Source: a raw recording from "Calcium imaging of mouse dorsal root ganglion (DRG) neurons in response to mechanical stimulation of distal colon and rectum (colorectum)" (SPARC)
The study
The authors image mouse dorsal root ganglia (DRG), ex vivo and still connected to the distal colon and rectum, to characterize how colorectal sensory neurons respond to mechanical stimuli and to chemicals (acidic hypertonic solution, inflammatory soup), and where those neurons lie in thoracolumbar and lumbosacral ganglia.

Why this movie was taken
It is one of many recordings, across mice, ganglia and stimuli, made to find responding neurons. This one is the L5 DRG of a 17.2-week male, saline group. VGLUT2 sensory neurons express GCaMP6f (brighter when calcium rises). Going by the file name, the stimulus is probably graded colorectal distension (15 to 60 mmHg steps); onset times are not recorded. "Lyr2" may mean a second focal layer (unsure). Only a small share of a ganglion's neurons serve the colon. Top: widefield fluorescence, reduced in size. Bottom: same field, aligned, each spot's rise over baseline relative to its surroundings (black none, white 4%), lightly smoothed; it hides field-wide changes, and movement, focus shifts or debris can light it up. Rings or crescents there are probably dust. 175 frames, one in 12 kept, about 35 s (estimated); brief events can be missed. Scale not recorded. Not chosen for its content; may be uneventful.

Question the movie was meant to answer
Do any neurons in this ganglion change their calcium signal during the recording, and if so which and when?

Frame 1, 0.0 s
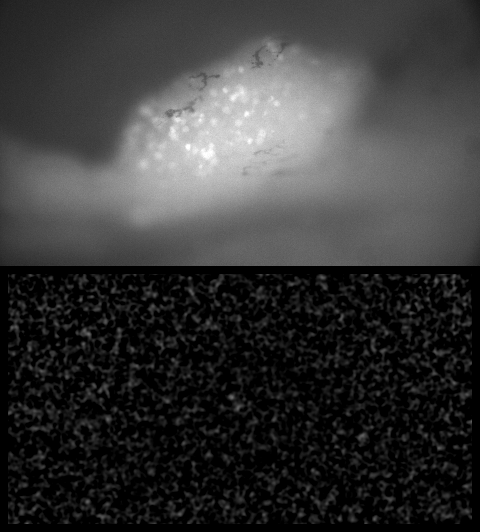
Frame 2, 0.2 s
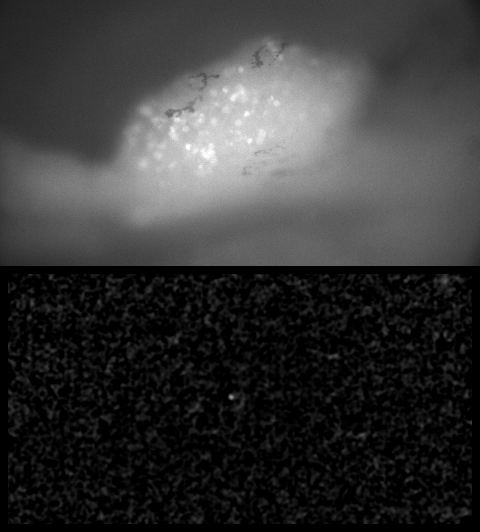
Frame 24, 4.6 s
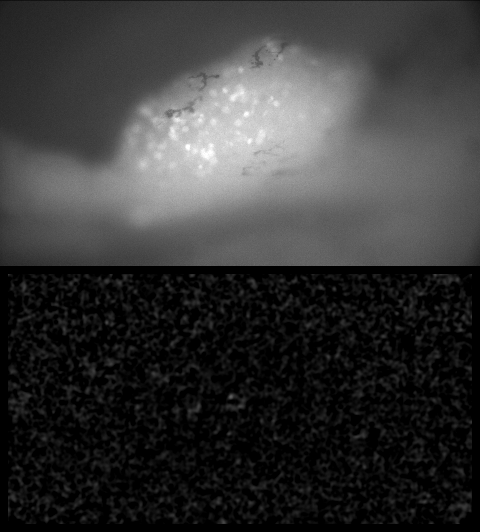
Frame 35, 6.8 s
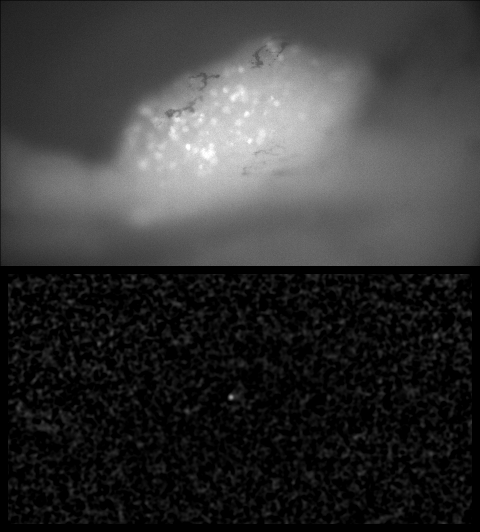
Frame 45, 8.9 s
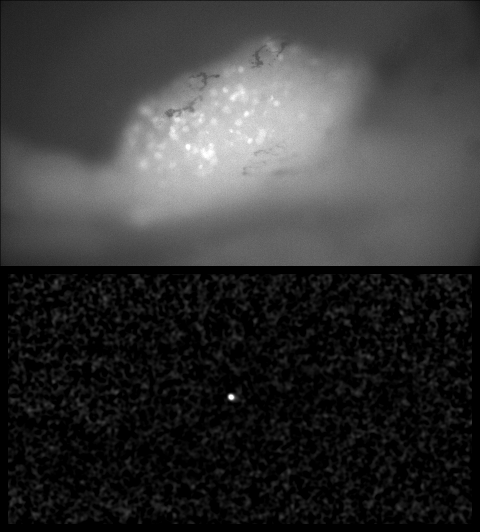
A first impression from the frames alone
A single VGLUT2 cell shows three separate calcium episodes while dozens of neighbours stay silent. Frames: the same fixed spot brightens from the start to about 4 s. It brightens more strongly from 6.4 s (peak near 8.4 s, nearly cleared by 15 s), then weakly at about 19.3-21 s. The first two episodes also appear in the raw fluorescence, and no other soma rises and holds. Established knowledge: spikes reaching a DRG soma open voltage-gated calcium channels, and GCaMP6f reports the calcium; an earlier study found very few colorectal afferents in L5 [PMC6513768]. Inference: this could be a rare L5 colorectal afferent, or an ectopic or spontaneously active cell. It is the only convincing activity in the movie and directly answers its question.

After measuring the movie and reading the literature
One ganglion cell fires, apparently not with distension
One small nerve cell in a mouse ganglion, against 122 quiet neighbours, brightened before any inferred gut stretch and again during the gentlest one but not clearly during the strongest, so in this one recording it does not follow how hard the gut is stretched.

What could not be tested comes first. There is no unstimulated recording, no pressure log, no full-rate trace and no repeat distension run at this focus. That the cell is spontaneously active is therefore an inference from one cell in one recording.

The observation itself holds. In the raw fluorescence, one compact spot in the middle of the L5 ganglion brightens and dims in place. It is rising as the movie opens, peaks at +6.4% near 1 s, sinks to about +2%, climbs from about 6.3 s to +8.6% at 8.4 s, then decays over some seven seconds. A third bump at 19.4-21 s is only 0.8% but exceeds anything in 122 other somata, none of which rises more than 1.1%. A whole-ganglion map finds no other such spot. Unaligned pixels give the same trace, the surround is flat and the centre does not move, so motion, focus, alignment, lamp or dust do not explain it. Keeping one frame in 12 cannot create episodes lasting seconds, though it hides individual spikes.

The interpretation can be narrowed, because the movie carries a rough stimulus clock. The stabilised stack's border plus residual shift shows four growing displacements of about 5 s from near 4.5, 11, 17.5 and 24 s, as expected from the paper's 15, 30, 45 and 60 mmHg steps. The last three recur in the other-focus run; another mouse's labelled distension shows a similar spacing, and a third distension movie does not.

On that clock the cell is bright before any step. It brightens strongly in one step of four, the weakest; it shows the small bump at 45 mmHg and no 3% response at 30, 45 or 60 mmHg, where added 3% transients were always recovered. Responses of 1.5% would often be missed. No lag up to 5 s links it to the steps better than chance. It fits neither muscular class in the paper, nor the seven L5 colorectal cells reported earlier, all high-threshold. Of the first reader's two options, ongoing activity is favoured over a distension-coding colorectal afferent.

Evidence on the other side: the largest episode starts about 1.8 s into the 15 mmHg step and the small bump also lies in a step, so a weak, adapting colonic response remains possible. Two other cells in this ganglion show irregular episodes, but both may be evoked: one starts as the ganglion moves under shear, and the other correlates with motion.

Spontaneous activity in about a tenth of neurons is known from control mice in vivo (PMC11017743). What is left as new is one probable further example, ex vivo. Practically, this cell should not be scored as a distension responder on this run.

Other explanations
1) Colorectal low-threshold afferent that answered 15 mmHg, then adapted or was inhibited: about 17%. For: episode 2 and the small bump lie inside steps. Against: episode 1 came before any step, late start, decay outlasts the step, no 3% response at 30-60 mmHg.
2) Colorectal afferent driven by gut contraction or by an earlier, unrecorded stimulus: about 13%. For: the 2019 Krebs contained nifedipine, the 2021 recipe lists none; the cell is already lit at frame 1. Against: ganglion still at 0-4 s; quiet under shear at the same focus. Untested: gut movement was not recorded.
3) Calcium rise without spikes, local damage, or a non-neuronal cell: about 8%. For: slow rise, small and dim at rest; single spikes are not visible. Against: recovery after each episode; VGLUT2-restricted expression. Untested.
4) Motion, focus, dust or debris: about 2%. Against: fixed centre, flat surround, same result without alignment, brightest when motion is small.

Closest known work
Nearest: PMC11017743 (opened), in vivo GCaMP6s of L4 ganglia: about 10% of neurons spontaneously active in control mice; it cites GCaMP3 work at 0.13-0.19%. Same phenomenon; differs in indicator, ganglion and in vivo state. Left as new: only one further probable example, ex vivo in L5 with the colorectum attached.
PMC7991386 (opened): same laboratory, mice and protocol; evoked responses only.
PMC6513768 (opened): 7 of 791 colorectal afferents were in L5, all 7 high-threshold muscular; this cell does not fit that class.
PMC12140901 (opened): clustered firing after nerve injury, none in uninjured ganglia; here one cell, no cluster.

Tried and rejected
Motion, focus or alignment: rejected. Lamp warm-up for episode 1: rejected, surround and 122 somata do not change. Bleaching: ganglion mean falls under 1%. Excerpting one frame in 12: sampling is about 0.2 s, against a 1.3 s single-spike transient in the paper, so it cannot create seconds-long episodes but hides spike timing. Lyr1_2 as a simultaneous view: correlation at the site 0.13, map SD 0.088, step-1 motion differs; not usable. First range map was swamped by border artefacts; replaced. Cell B as distension-locked: undecided. For: its correlation with motion, 0.33, beats every circular shift, and it rises in 2 of 4 steps (30 and 60 mmHg, +3.7 and +3.5%). Against: pressure r 0.08, on/off 0.02, lag-scan p 0.47, strongest after the last step. Shear timing from motion: movement changes near 4.5 s and after 19-23 s, too irregular to time the flow. 20200930_L1 as a positive control: two sites follow the staircase but may be motion artefacts; used for cadence only.

